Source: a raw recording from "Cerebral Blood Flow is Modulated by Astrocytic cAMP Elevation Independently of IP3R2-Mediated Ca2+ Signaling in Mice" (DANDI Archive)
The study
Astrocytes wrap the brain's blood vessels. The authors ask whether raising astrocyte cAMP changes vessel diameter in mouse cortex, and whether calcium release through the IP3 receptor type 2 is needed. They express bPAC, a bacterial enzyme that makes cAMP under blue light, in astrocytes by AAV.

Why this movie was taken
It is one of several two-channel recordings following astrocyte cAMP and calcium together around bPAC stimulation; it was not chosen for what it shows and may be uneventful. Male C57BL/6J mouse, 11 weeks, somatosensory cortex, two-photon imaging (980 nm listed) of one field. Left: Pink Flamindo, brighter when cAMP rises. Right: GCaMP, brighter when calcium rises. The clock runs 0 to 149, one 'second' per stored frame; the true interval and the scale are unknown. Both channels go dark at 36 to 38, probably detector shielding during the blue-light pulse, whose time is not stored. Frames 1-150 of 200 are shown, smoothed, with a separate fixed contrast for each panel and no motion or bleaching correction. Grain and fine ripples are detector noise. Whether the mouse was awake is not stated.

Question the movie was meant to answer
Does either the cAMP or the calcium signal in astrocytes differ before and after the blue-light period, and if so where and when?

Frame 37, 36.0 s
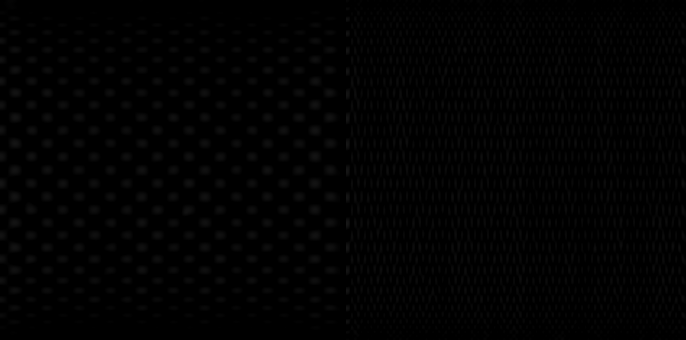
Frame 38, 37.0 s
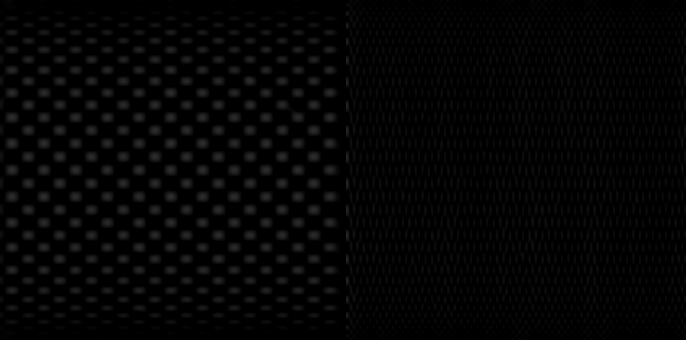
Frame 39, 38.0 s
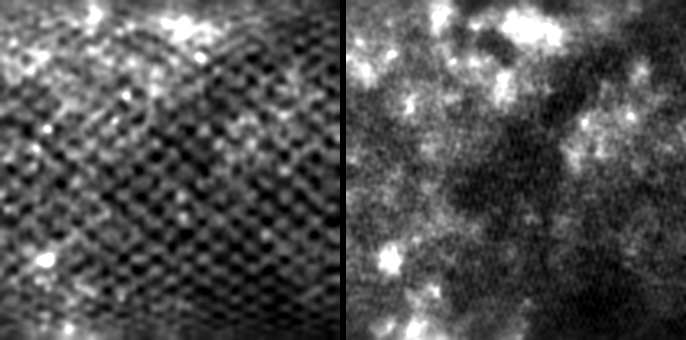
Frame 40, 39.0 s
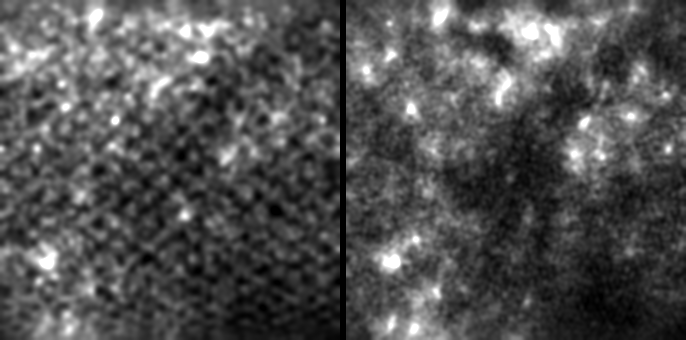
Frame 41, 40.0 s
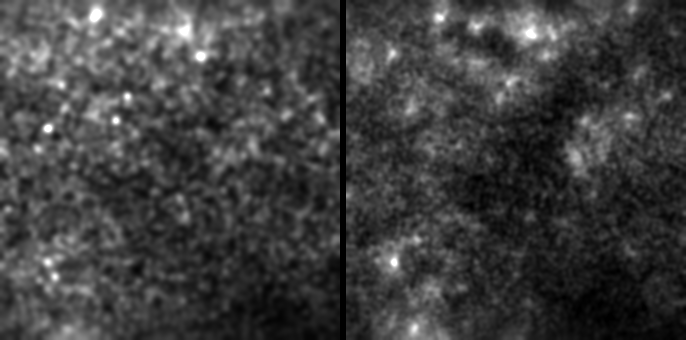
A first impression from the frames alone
Synchronous astrocyte calcium surge, already high when detection returns and nearly gone within four frames. Seen: GCaMP is about 2.4 times its earlier level at 38 s in every territory. It holds at 39 s, falls to about a third of the rise at 40 s and is nearly gone by 42 s, with no wavefront. Known: bPAC-made cAMP usually outlasts the flash by seconds, and arousal noradrenaline can raise calcium across many astrocytes together. Inference: either all cells received the trigger together, as from light on bPAC or a diffuse neuromodulator, or a wave crossed the field unseen in the dark period. The brief plateau and steep fall suggest a triggered release that ends itself rather than calcium tracking cAMP. Most of this is already in the notes; the cause is what remains open.

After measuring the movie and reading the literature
Brief astrocyte calcium surge after blue light
In all five recordings opened, calcium in the brain's support cells jumped across most of the field just after a blue-light pulse and faded within about four frames, but without recordings lacking the light-driven enzyme the cause cannot be told.

What could not be tested comes first: no movie without bPAC, with sham light or without IP3R2 was available, so the cause of this event is open.

What is seen is clear. When detection returns after two dark frames, GCaMP in the astrocyte field stands at 2.43 times baseline, holds at 2.32, then falls to 1.45, 1.20 and 1.10. In the main movie 97.6% of blocks take part. The first reader's description of size, plateau and decay is correct. The surge recurs in 5 of 5 recordings, probably three fields, with peaks of 1.84 to 2.43. Its pattern differs from place to place and matches between two recordings of the same field, which a detector rebound would not give. Smoothing and contrast scaling could blur or clip it but not create it.

'Synchronous, no wavefront' goes too far. In the main movie the rise happened in the dark. In the other four it looks patchy, but two of their first lit frames are displaced, so only two show a late peak cleanly.

The red cAMP channel is partly deceptive. Its flash follows the calcium map with slope 0.13-0.18 in 5 of 5 movies, so much of it is green signal leaking into red. After correction a rise of several per cent outlasts the calcium in 4 of 5; 16130345 shows none. This fits calcium that does not follow cAMP level, but it rests on the leak estimate.

Two causes remain nearly equal. Startle or sensing of the light (0.42) is supported by displaced tissue at the pulse in 2 of 5 movies and small calcium rises around unstimulated movements in those two. The same laboratory saw opsin-free awake mice respond to cortical LED light, in vessels (PMC10487464). Against it, 3 of 5 movies lack such displacement, 16130349 moves often with no calcium excursion, and movement-linked rises are much smaller. bPAC-made cAMP (0.43) fits a surge in 5 of 5 movies, and Gs-DREADD sometimes raises astrocyte calcium; yet a beta agonist raised cAMP without calcium in olfactory bulb.

The nearest opened paper is PMC6981284: startle gives large astrocyte calcium without detectable cAMP, with these probes but no bPAC. What is left as new is the time course after bPAC light, and the source paper, which could not be opened, probably treats it. The deciding test is the same light in GCaMP mice without bPAC, with movement recorded.

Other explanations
(A) The animal senses the light or shutter and is startled; noradrenaline raises astrocyte calcium: about 0.42. For: 2 of 5 movies are displaced in the first lit frame: 16130345 by 2.5 px (pre-pulse SD 0.26) and 16130342 in focus/position, resembling its own unstimulated frame 127 (r 0.82 against 0.56). In 16130345 both unstimulated shifts (clock 99, 138) are followed within 2-3 frames by GCaMP excursions (101-104, 141), and in 16130342 the one at 127 coincides with a rise (1.22). Opsin-free awake mice respond to cortical LED light in vessel diameter (PMC10487464); startle raises astrocyte calcium without detectable cAMP (PMC6981284). Against: 3 of 5 have no pulse-specific displacement yet show the surge; 16130349 has at least 13 later shift frames and 0 calcium excursions; 16130345 (50-53, 64) and 16130342 (74-79) have excursions with no shift above 1.5 px; movement-linked rises are far smaller (1.05-1.22 against 2.3-2.4); wakefulness unstated. A and B may combine.
(C) Direct action of blue light or heat, about 0.08. Wild-type slice astrocytes showed no calcium change (15 cells, 1 mouse; PMC12440239); not tested here.
(D) Detector, focus or motion alone, about 0.07. Against: place-specific repeatable pattern; main has no large shift. For: first frames of 16130345 and 16130342 are contaminated.
(E) A wave hidden in the dark period: untestable in main; no consistent planar sweep in the other four (R2 0.00-0.38).
(F) Blue-light photochemistry of Pink Flamindo as the source of its tail: not tested; little seen in HeLa cells (PMC5544736).

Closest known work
Nearest opened: PMC6981284: GCaMP and Pink Flamindo in cortical astrocytes; startle or brief noradrenergic stimulation gives large calcium and no significant cAMP change, with PMTs shuttered during light. Same probes and calcium-dominant response; differs in having no bPAC.
PMC12260423 (source; tried, not open).
PMC10487464 (opened, 23): same group, blue light on somatosensory cortex; opsin-free awake controls dilate too. Differs: Gq opsin, vessel readout when awake.
PMC8019746 (opened, 37): 1 s light on Optoα1AR gives astrocyte calcium under urethane. Differs: Gq, not cAMP.
PMC5544736 (opened, 21): Pink Flamindo with bPAC in HeLa cells; astrocytes in vivo with drugs only.
PMC10083367 (opened, 29): review; Gs-DREADD raises astrocyte calcium in some studies, not another Gs receptor.
PMC13355343 (opened, 30, 35): olfactory bulb; beta agonist gives cAMP without calcium.
PMC12554215 (opened, 19): red-light cyclase in cortical astrocytes; LTP does not need IP3R2.
PMC11543908 (opened, 22): light in opsin-free brain drives visual cortex.
PMC12440239 (opened, 36): no blue-light response in opsin-free slice astrocytes.
Left as new against what was opened: the calcium time course after bPAC light in vivo, which the unread source may already report.

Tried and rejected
Uniform detector gain (place-specific fold). Partial-frame shutter opening (no row step at +1). Saturation as source of the plateau (at most 1.7% of GCaMP pixels in main; it only lowers the measured peak). Lateral drift in main (at most 0.6 px). Consistent planar wave. Main's red flash as cAMP (mostly leak). Startle as the preferred cause: withdrawn after counting (2 of 5 displaced at the pulse; 16130349 moves often without calcium). Processing: the 2-3 px spatial smoothing, resizing and fixed contrast cannot create a rise in time, but they blur cells and clip peaks. Whether stored frames are themselves averages is unknown; frames 151-200 were not seen; the rise in the dark frames is lost. No time in seconds is claimed.

